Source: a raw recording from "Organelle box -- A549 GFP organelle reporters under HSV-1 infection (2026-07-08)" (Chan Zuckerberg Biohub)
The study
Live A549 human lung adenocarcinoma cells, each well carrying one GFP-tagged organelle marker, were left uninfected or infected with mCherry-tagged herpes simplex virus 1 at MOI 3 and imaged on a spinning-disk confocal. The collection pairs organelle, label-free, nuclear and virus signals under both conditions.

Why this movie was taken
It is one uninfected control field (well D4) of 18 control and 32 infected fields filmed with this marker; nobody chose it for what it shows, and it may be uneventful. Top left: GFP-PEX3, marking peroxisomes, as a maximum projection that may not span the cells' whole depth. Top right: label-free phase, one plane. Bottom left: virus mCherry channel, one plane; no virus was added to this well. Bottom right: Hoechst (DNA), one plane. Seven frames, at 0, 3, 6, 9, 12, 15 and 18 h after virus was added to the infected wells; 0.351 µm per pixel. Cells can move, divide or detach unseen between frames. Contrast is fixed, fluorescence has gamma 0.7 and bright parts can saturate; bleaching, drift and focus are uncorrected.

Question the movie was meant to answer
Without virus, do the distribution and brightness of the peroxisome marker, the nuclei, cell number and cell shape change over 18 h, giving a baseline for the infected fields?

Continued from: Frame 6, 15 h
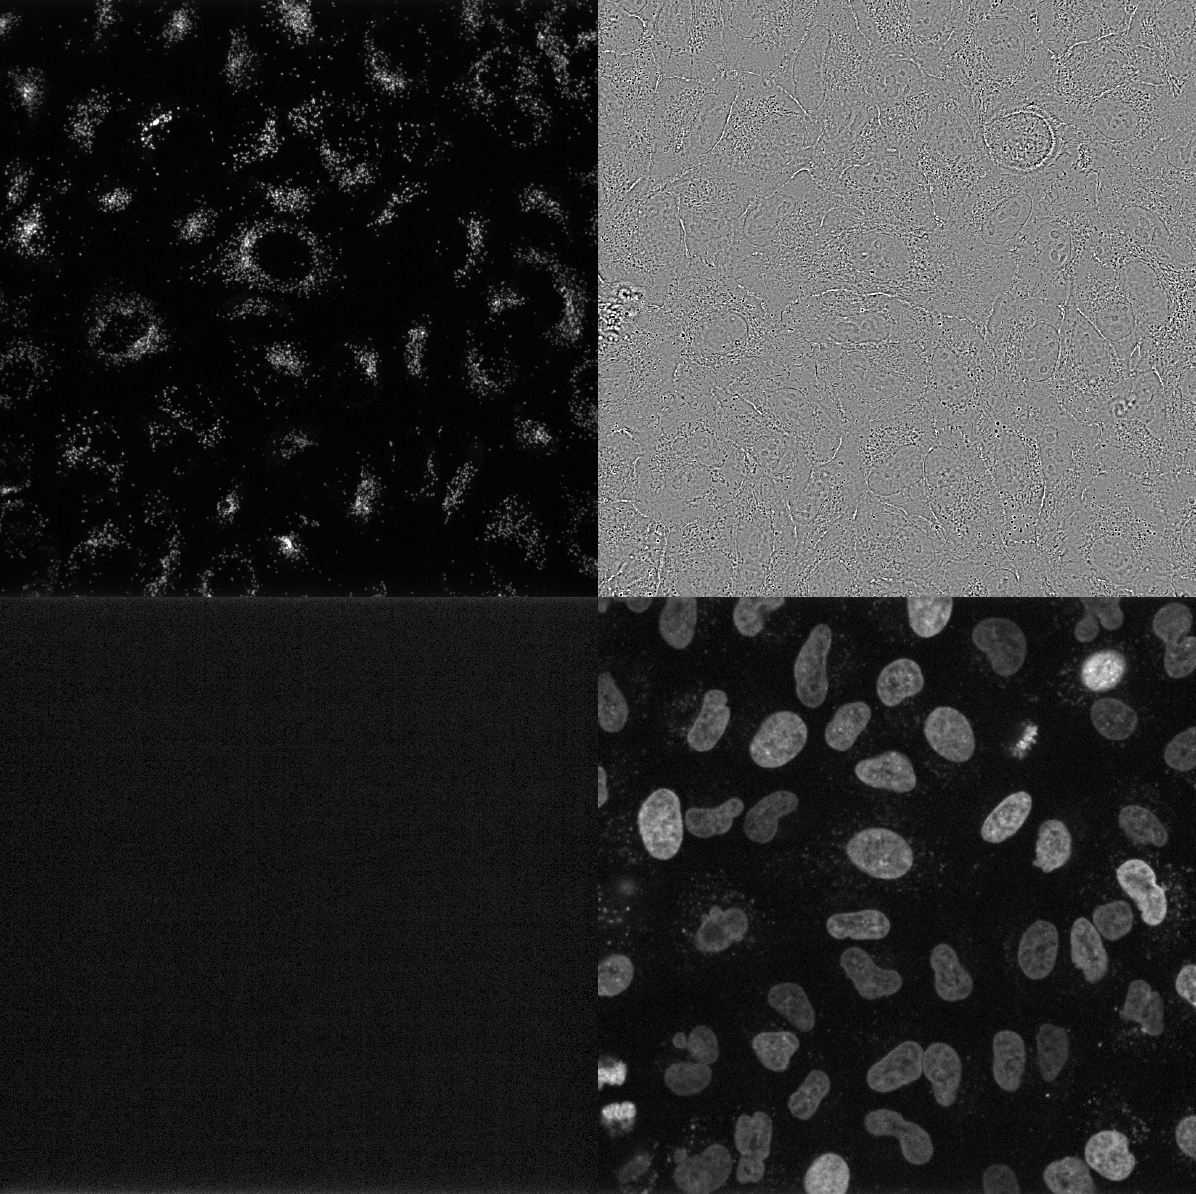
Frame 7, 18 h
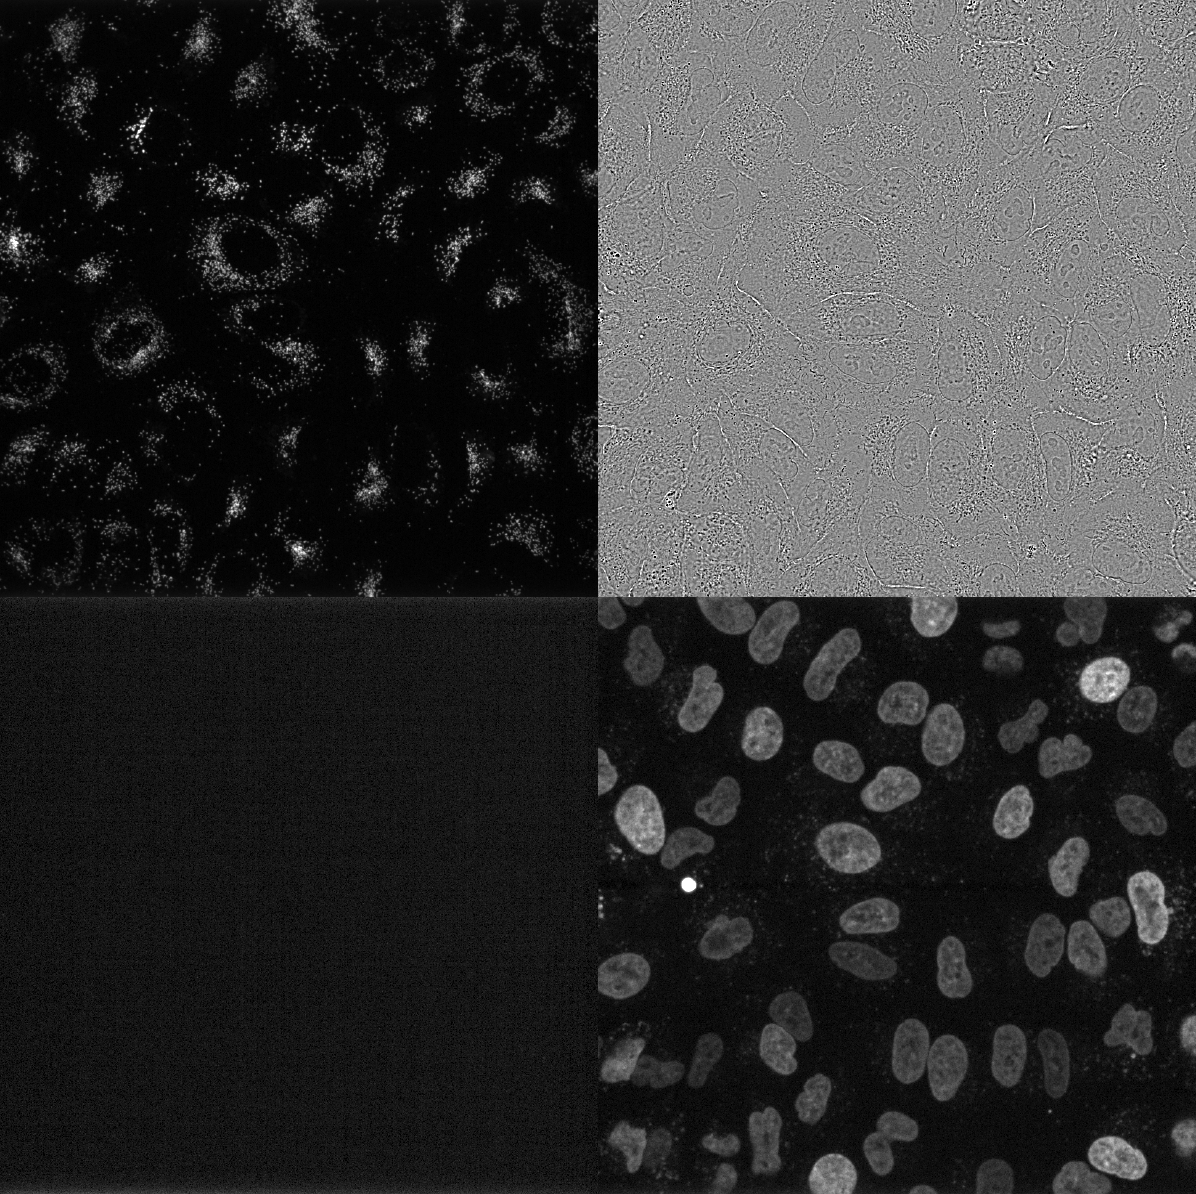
The uninfected cells are still dividing at 18 h. The metaphase cell at the upper right has left mitosis: its plate is gone, replaced by two flattened daughters with lobed nuclei. Its scattered puncta have regathered into one small and one brighter cluster, about threefold apart in GFP, so the two daughters probably inherited unequal shares, although focus could exaggerate the difference. Just above, an interphase nucleus has become two small, faint nuclei in a still-rounded, granular cell, probably in late telophase. Its peroxisome cluster has dispersed, and most visible puncta surround one of the two nuclei, though depth may hide others. The left-edge anaphase has probably also yielded two irregular daughter nuclei.

The refractile remains of the dead cell have largely gone, probably detached. A compact, very Hoechst-bright sphere nearby, about 5 µm across, could be pyknotic DNA or debris.

The large central ring persists around its nucleus. The baseline is therefore a filling sheet with cell-cycle-linked peroxisome redistribution and occasional loss. Total GFP-PEX3 in the field has barely changed since 0 h while nuclei have risen from about 45 to 65, so GFP per nucleus is down by roughly a third and the typical punctum is about a quarter dimmer; dilution by division, bleaching and focus could all contribute. Virus signal is absent.

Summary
Uninfected A549 cells kept cycling, and most visible peroxisome rearrangement followed their divisions. In interphase, GFP-PEX3 marked separate puncta in perinuclear clusters, crescents or rings, probably held there by dynein on microtubules. Several mitotic cells at 6, 12 and 15 h instead had looser, fainter puncta; a probable prophase cell at 12 h still kept its crescent. In anaphase at 12 h, dispersed puncta lay in two groups, and by 15 h each daughter had a compact cluster, nearly equal in GFP and together matching the mother. This supports sharing of existing peroxisomes, then regathering, probably as the interphase microtubule array re-formed. The rounded cells showed only about a quarter of their earlier GFP, which returned afterwards, so the projection probably misses part of a rounded cell. Another cell, in metaphase at 15 h, left daughters with clusters about threefold apart at 18 h. The sheet filled its early gaps. A cell at the left, whose nucleus was budded from 0 h, still held peroxisomes at 12 h but was reduced to refractile remains by 15 h. The large central ring cell did not visibly divide, though its ring became denser on one side.

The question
Partly answered. Nuclei in view rose from about 45 at 0 h to about 65 at 18 h, including edge nuclei and migrants. Cells closed gaps, rounding briefly for mitosis. Peroxisome patterns changed mainly through division and modest shifts in interphase. Brightness did drift: total GFP stayed within about 10%, but GFP per nucleus fell by roughly a third and the typical punctum dimmed by about a quarter. Puncta dimmed by a fifth to a quarter in three other control fields too, though in the two from another, sparser well GFP per nucleus did not fall consistently. Dilution by division, bleaching, focus and projection depth are not separable; the central ring cell kept its total GFP while the left ring cell lost about a quarter. Median nuclear Hoechst fell by about half, partly because many nuclei are new daughters, yet the central nucleus did not dim. Lobing existed at 0 h. Virus signal stayed absent. Infected fields should be compared at the same time point, cell-cycle stage and density; these few fields only begin to show variation among controls.

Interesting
1. One cell left of the upper centre kept unusually large, bright, sparse puncta from 0 to 18 h without visibly dividing, and they gathered beside its nucleus by 15 h. Its total GFP was ordinary, which favours failed peroxisome fission over excess PEX3, although saturation hides some signal. The phenotype is clear; the cause is a guess. Test with catalase and PMP70 staining, electron microscopy and DRP1 or PEX11β manipulation.

2. Fine Hoechst-positive specks surround some nuclei, including the left ring-bearing cell throughout and the cell that later died. They could be mitochondrial DNA, cytosolic DNA, dye in lysosomes or mycoplasma, which could alter antiviral signalling. Moderate confidence that they are real. Test with mycoplasma PCR, DNase and mitochondrial or lysosomal co-labels.

3. Several new daughters have lobed nuclei (9 and 18 h), and one mitosis at 6 h had separated chromosome clumps. Chromosome missegregation is plausible, with Hoechst or light stress a possible contributor; confidence is low to moderate. Test with five-minute imaging of labelled histone and lamin, with and without Hoechst.

